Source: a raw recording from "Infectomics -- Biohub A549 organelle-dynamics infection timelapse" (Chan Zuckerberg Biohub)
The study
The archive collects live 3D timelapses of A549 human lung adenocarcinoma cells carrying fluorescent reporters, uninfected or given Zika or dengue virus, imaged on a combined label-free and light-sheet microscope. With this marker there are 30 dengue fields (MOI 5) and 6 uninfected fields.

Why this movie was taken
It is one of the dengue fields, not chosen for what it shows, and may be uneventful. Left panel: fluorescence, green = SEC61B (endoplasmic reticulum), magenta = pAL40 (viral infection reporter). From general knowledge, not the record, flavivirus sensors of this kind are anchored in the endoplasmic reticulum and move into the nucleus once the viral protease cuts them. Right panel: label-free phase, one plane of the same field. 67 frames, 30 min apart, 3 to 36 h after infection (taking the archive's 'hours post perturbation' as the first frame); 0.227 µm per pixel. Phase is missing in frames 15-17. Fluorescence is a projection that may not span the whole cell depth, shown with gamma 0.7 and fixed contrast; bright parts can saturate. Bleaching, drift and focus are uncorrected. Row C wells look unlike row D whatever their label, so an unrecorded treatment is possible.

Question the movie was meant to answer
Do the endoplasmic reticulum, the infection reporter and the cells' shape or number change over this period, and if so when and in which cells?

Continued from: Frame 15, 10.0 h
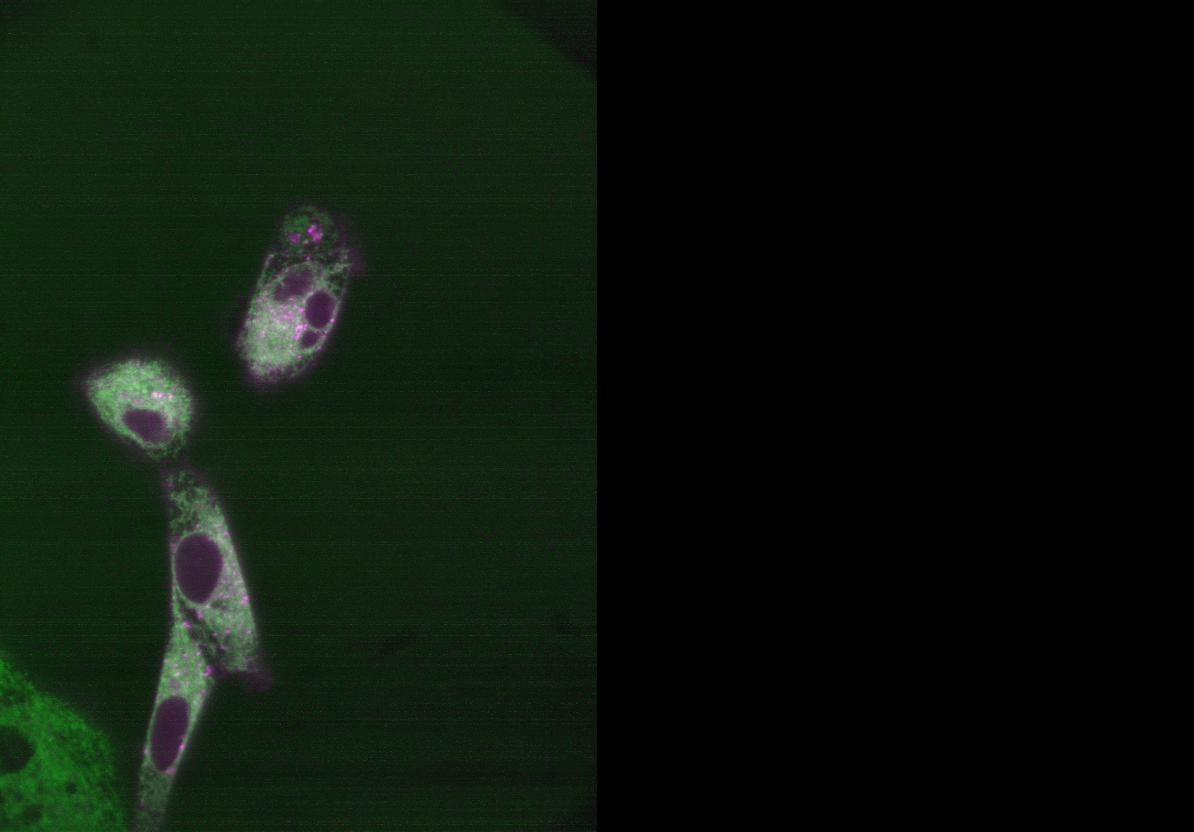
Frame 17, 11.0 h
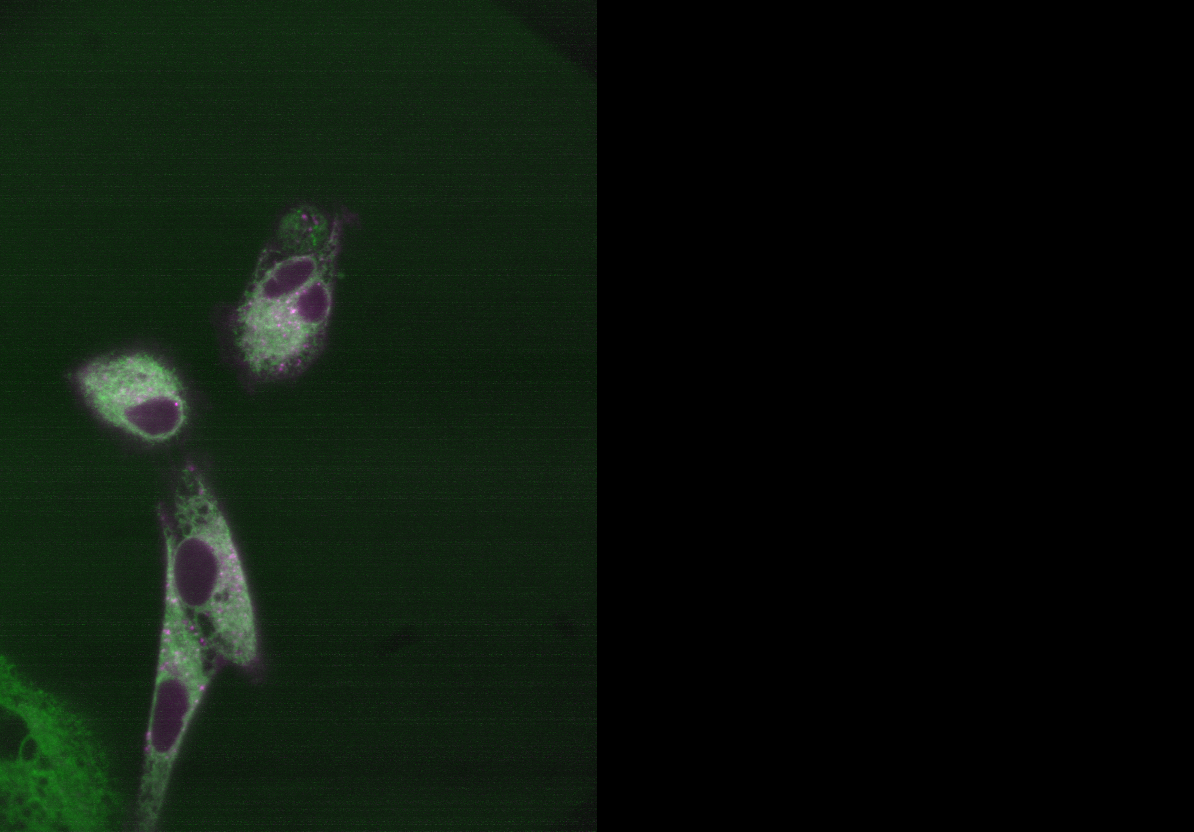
The separating cells finish withdrawing their ER from the bridge, still without evidence of reporter cleavage: nuclear pAL40 dims slightly and its ratio to the cytoplasm does not rise. At 10.5 h the upper cell keeps a tuft of ER tubules beside its nucleus, near the lower cell's thin tip. By 11.0 h that tuft is gone, its nucleus lies against the facing edge and most ER fills the opposite, tapering side. The cell body has not moved away, so this is a change of polarity rather than migration so far, and without phase a fine remaining tether cannot be excluded.

The lower cell keeps an open, polygonal ER network in its neck while its pAL40-rich foot shrinks after 10.5 h, consistent with ruffle retraction. The cell that entered earlier extends a thin process past its neighbour's nucleus, probably using that cell's side as a guide.

In the compact group, the smallest nuclear profile enlarges at 10.5 h, then disappears. Covering ER or movement in depth is likelier than rapid nuclear growth and loss, so its apparent size is weak evidence for a micronucleus. Its puncta cluster and then thin out again, as mobile vesicles could.

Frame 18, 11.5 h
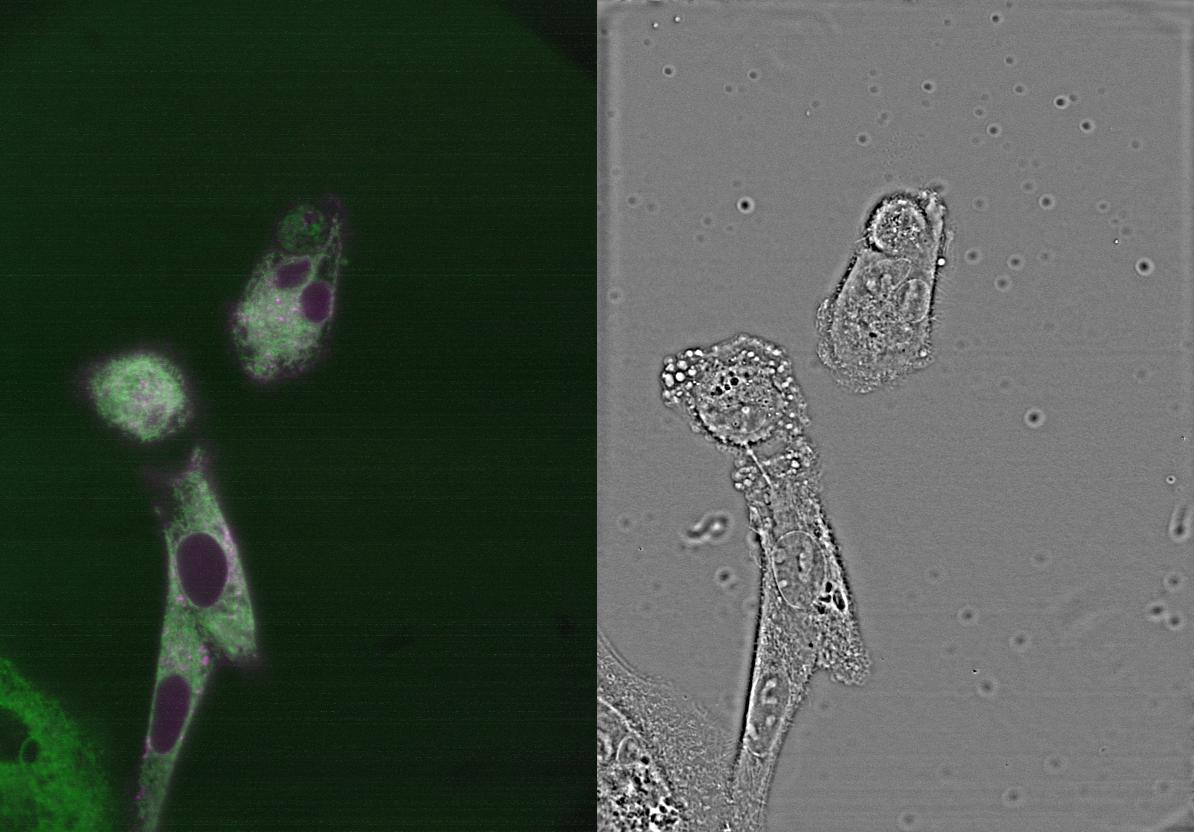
The separated cells have withdrawn their ER from the gap but are still joined. With phase back, a thin straight fibre and a bleb-edged margin lie between them, so the 11.0 h ER withdrawal was not full separation. The contact is nearly free of SEC61B, with only a haze of pAL40.

In the upper cell, ER now covers the nucleus and its rim is lost from the fluorescence. Phase still shows a round nuclear outline with a nucleolus-like body in the cell's lower half, so overlying ER or a focal shift is likelier than envelope breakdown. Small dark inclusions cluster beside it. Large refractile beads line its spread margin, probably blebs or surface vesicles; contraction or stress could produce them, but the cell is not fragmenting.

In the neighbouring pair, ER fills the former openings near the nuclei, through tubule rearrangement or a change of plane. In the compact group, phase outlines the trailing body as a sharply bounded, granular sphere, favouring a separate cell remnant or engulfed body over a lobe.

Readable nuclei show no rise in pAL40 relative to their cytoplasm, so reporter cleavage remains unsupported.

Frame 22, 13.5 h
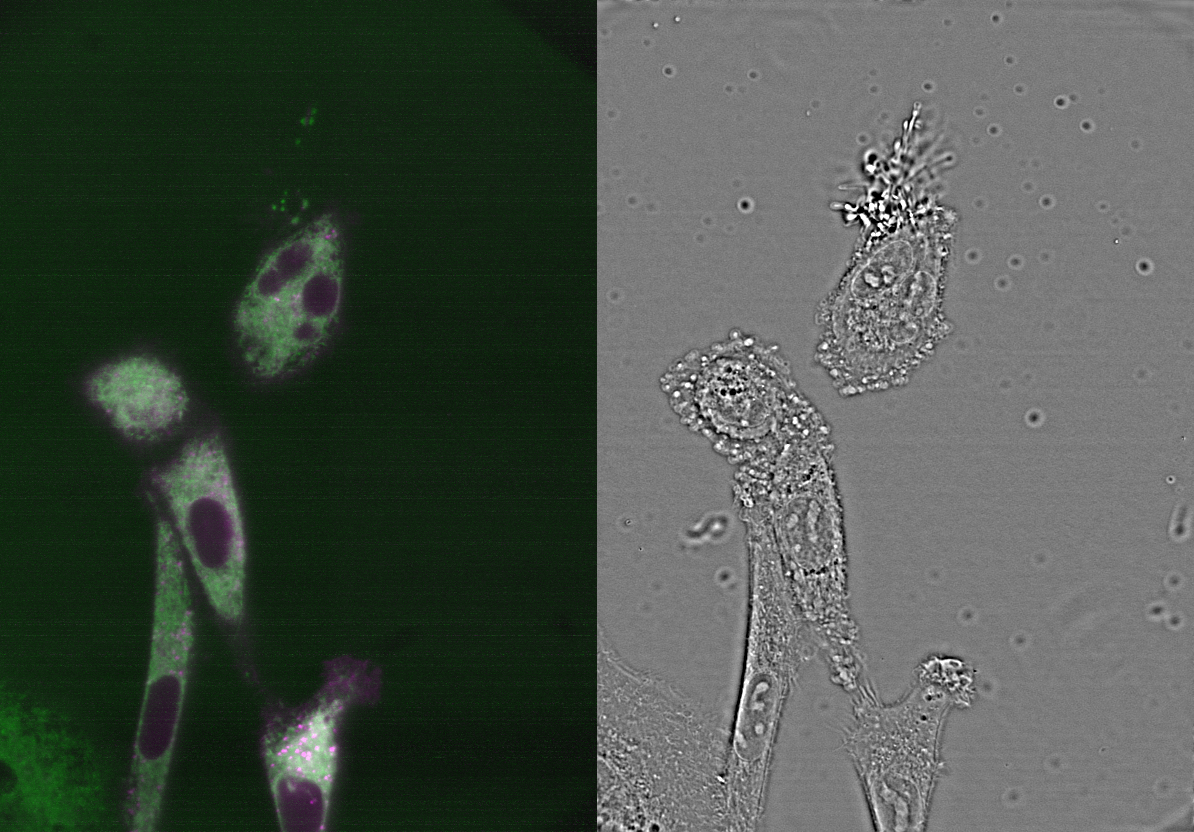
The rounded body trailing the compact group breaks up, probably by apoptosis or by collapse of an already dying remnant. It is still a sphere at 12.0 h, becomes a cluster of large blebs by 12.5 h, and by 13.5 h is spiky debris with scattered SEC61B-bright, pAL40-poor fragments. This rules out my trailing-lobe reading, but nothing ties the death to dengue. The adjoining cell survives with its ER intact. It now shows four nuclear profiles of unequal size, strengthening the case for a multinucleate or multilobed cell.

The sliding pair's ER bodies part along a SEC61B-free cleft by 12.5 h, but their thin margins still touch in phase, so the cells have not separated. The middle cell then reaches with a thin process toward a newcomer, whose pAL40-rich, SEC61B-poor ruffle swings from one side to the other, as it would in a cell testing directions. The upper cell's nucleus reappears briefly at 12.0 h, supporting overlying ER over envelope breakdown.

The newcomer is brighter than the residents in both nucleus and cytoplasm, but its nucleus is no brighter relative to its cytoplasm than theirs. The other readable nuclei stay unchanged over these two hours, so cleavage remains unsupported.

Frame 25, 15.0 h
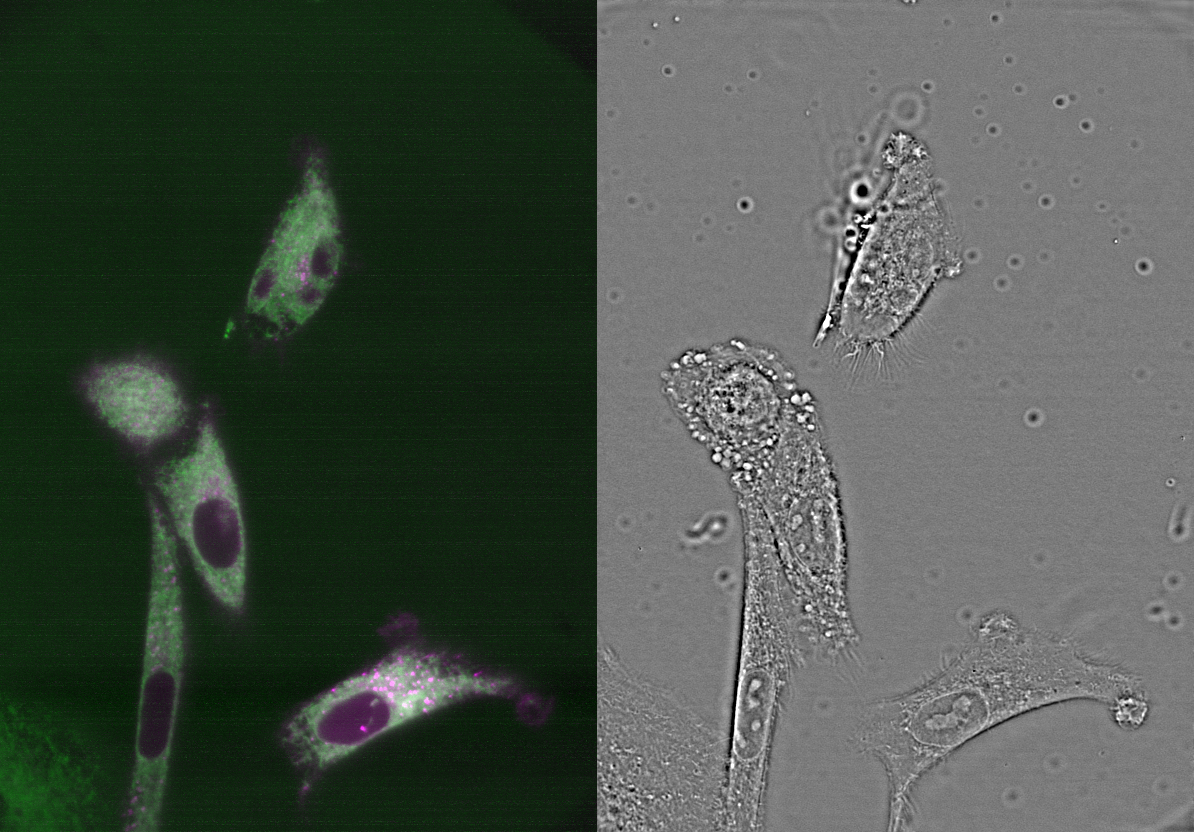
The newcomer is migrating past the others. The middle cell's thin process withdraws by 14.0 h, ending the contact at its tip, and the newcomer swings its long axis sideways behind a pAL40-rich ruffle. By 15.0 h that front narrows to a knob and a second ruffle opens on its flank, so it is probably testing another direction. Its mobile pAL40 puncta gather ahead of the nucleus, with a few over it, as endosomes or lysosomes might near the microtubule-organising centre. Its nuclear pAL40 settles at about 40% of the cytoplasmic level, the same proportion as in the residents, so cleavage remains unsupported.

The compact cell reverses polarity again: its beaded lower margin becomes retraction fibres by 15.0 h, while the opposite end tapers into a ruffle. The debris slides along its flank, probably stuck to its surface. Two of its four nuclear profiles appear as one elongated nucleus at 14.0 h, so the earlier count probably included lobes of one nucleus.

The upper cell's nucleus shows at 14.0 h and partly at 14.5 h, both in SEC61B and in phase; by 15.0 h ER covers it and the phase outline is unclear.

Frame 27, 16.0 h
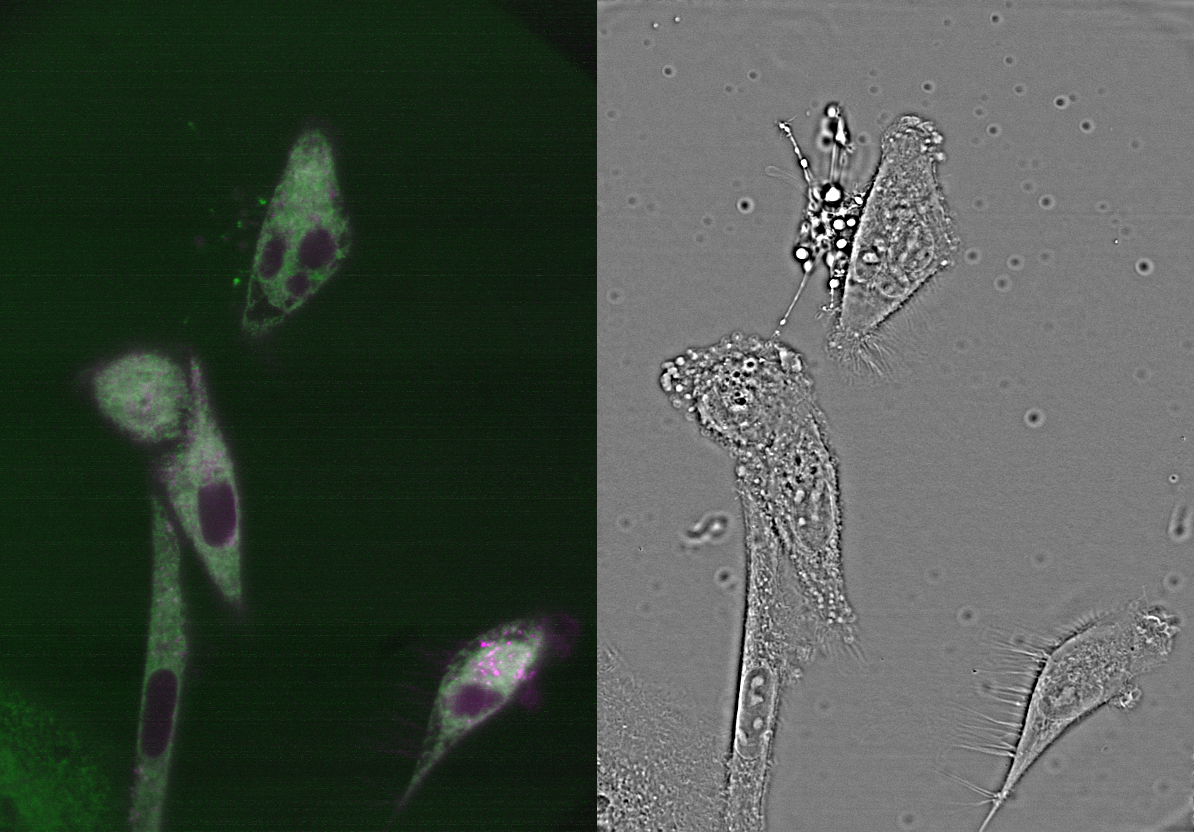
The newcomer commits to one of its two competing fronts and pulls in its rear, still without a sign that the reporter has been cut. The flank ruffle is gone by 15.5 h as the cell straightens behind its tip ruffle. By 16.0 h the body is much shorter and has left a comb of parallel retraction fibres along one side, so adhesions probably released quickly under actomyosin tension. Dense ER and pAL40 puncta lie ahead of its nucleus, whose smaller profile probably reflects ER overlap or rounding with the contraction. Its nuclear pAL40 does not rise.

The debris beside the compact cell opens into beaded strands, one reaching toward the upper cell. These could be drawn-out membrane, resembling the beaded protrusions of apoptotic cells. The compact cell's three nuclei enlarge in profile, probably as overlying ER shifts, and ER strands frame a clear space at its trailing corner.

The upper cell's nucleus shows only briefly at 15.5 h, while its neighbour extends a thin process along its side.

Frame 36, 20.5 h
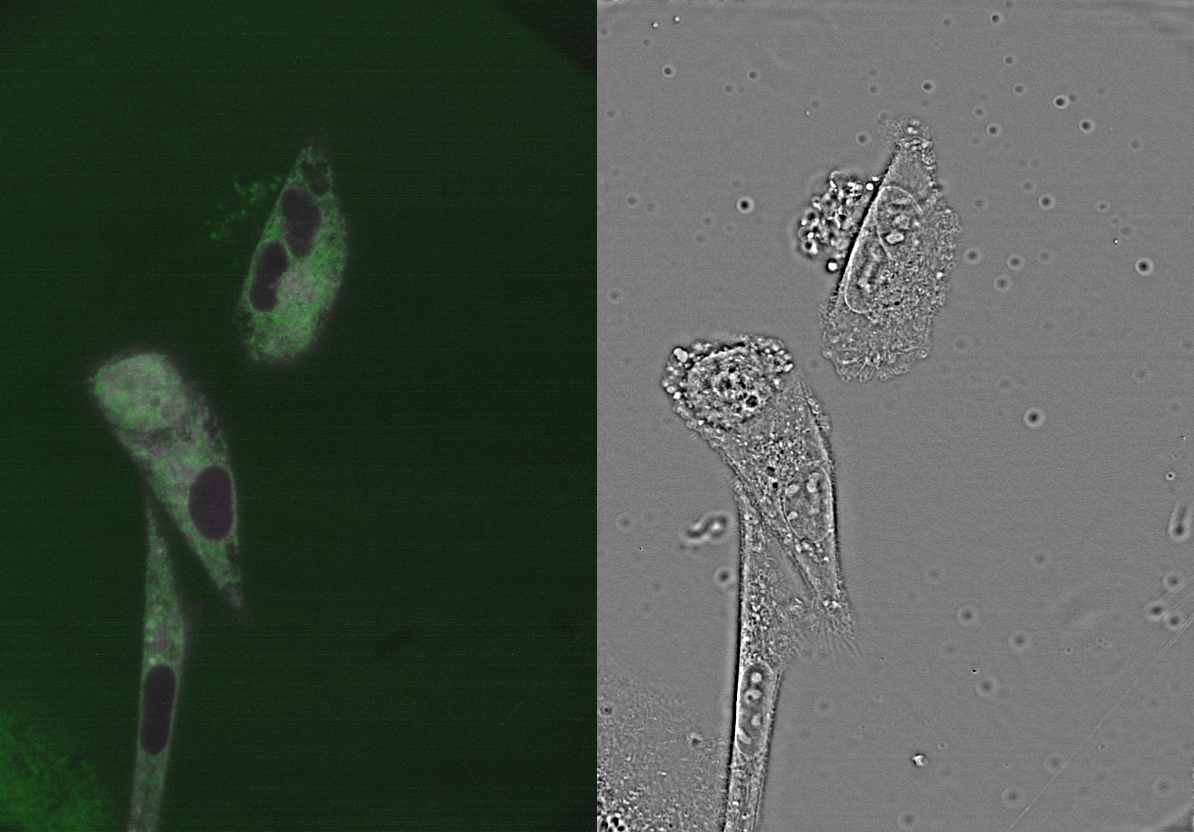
The surviving cells keep migrating and repolarising, and none shows the nuclear pAL40 rise expected from protease cleavage. By 20.5 h the middle cell's nucleus is about a quarter dimmer than at 16 h and holds roughly a fifth of its 3 h signal, yet its ratio to the cytoplasm is steady near 0.4. Nuclei of uninfected cells imaged the same way dim as steeply, so bleaching is the likely cause. The newcomer leaves the field behind a long thin tail, so its infection status can no longer be followed.

The compact cell reverses polarity again. Its retraction-fibre end becomes a broad, ruffled, ER-filled front by 19.0 h, while the opposite end narrows. Its three nuclear profiles, still distinct at 17.5 h, give way to two elongated ones lying along its straight edge, both also outlined in phase. Earlier counts therefore probably included lobes or vacuoles, and a binucleate cell now fits best. The debris strands retract by 18.0 h into a clump that stays on its flank.

The upper cell remains contracted and beaded. Its nucleus opens once more between 17.5 and 18.0 h and is then lost from both SEC61B and phase, leaving a continuous ER disc with dark inclusions. The middle cell's thin process beside it widens into a broad, ER-containing end, suggesting renewed spreading along that neighbour.

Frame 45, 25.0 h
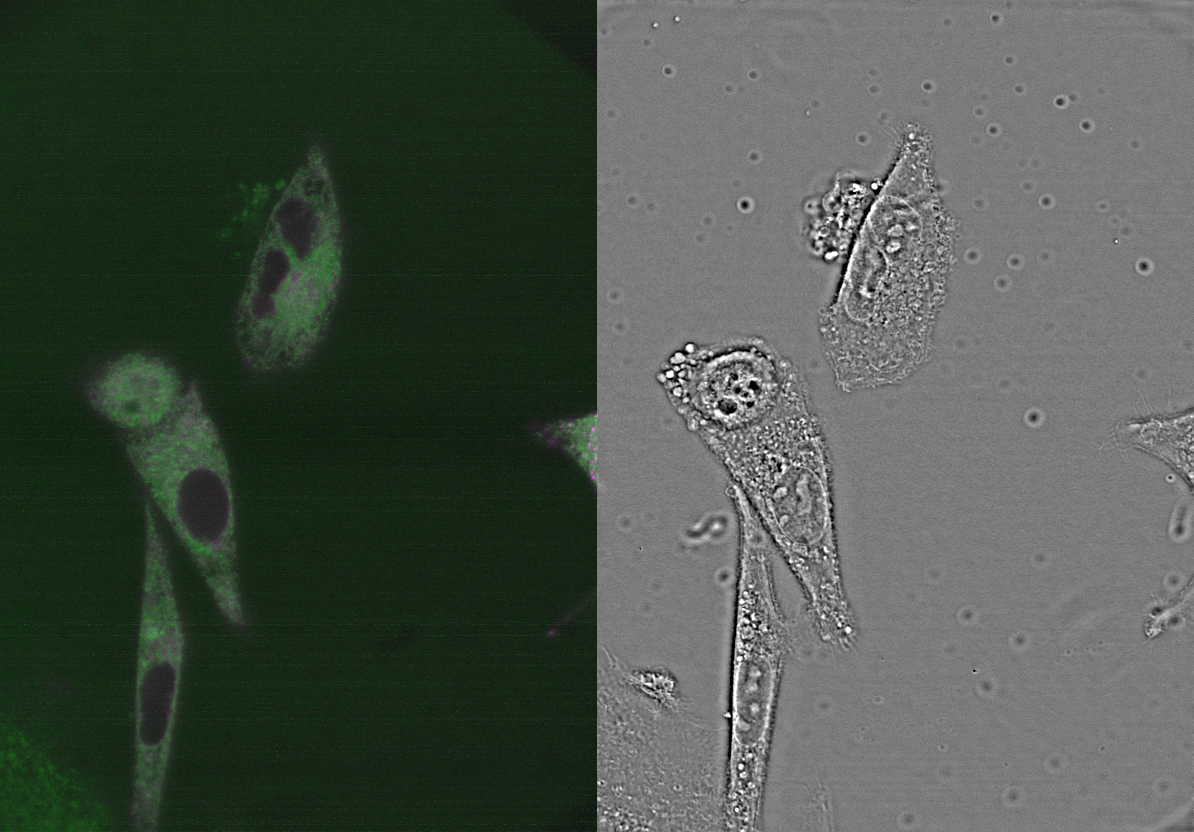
The surviving cells stay polarised and mobile, and the reporter still shows no protease cleavage: pAL40 in the readable nuclei does not rise, in absolute terms or relative to the cytoplasm. In the compact cell, ER progressively covers both nuclei until about 24.0 h, then they reopen by 25.0 h, one of them indented into lobes. That recovery fits shifting ER or focus better than nuclear shrinkage. Its front keeps a looser ER network.

The upper cell's surface beads now cluster along its outer side, exposing a smooth, ER-filled disc about 18 µm across. Dark inclusions in phase match at least one SEC61B-free gap, suggesting vacuoles or lipid droplets, possibly from stress. The ring in phase encloses this whole disc rather than a nucleus, and no nucleus shows inside it. The middle cell's tip trades retraction fibres for a blebby knob.

Another cell enters by 22.0 h behind a pAL40-rich, SEC61B-poor ruffle. Bright pAL40 puncta and ER follow as the ruffle shrinks, but its nucleus remains out of view, so infection cannot be judged.

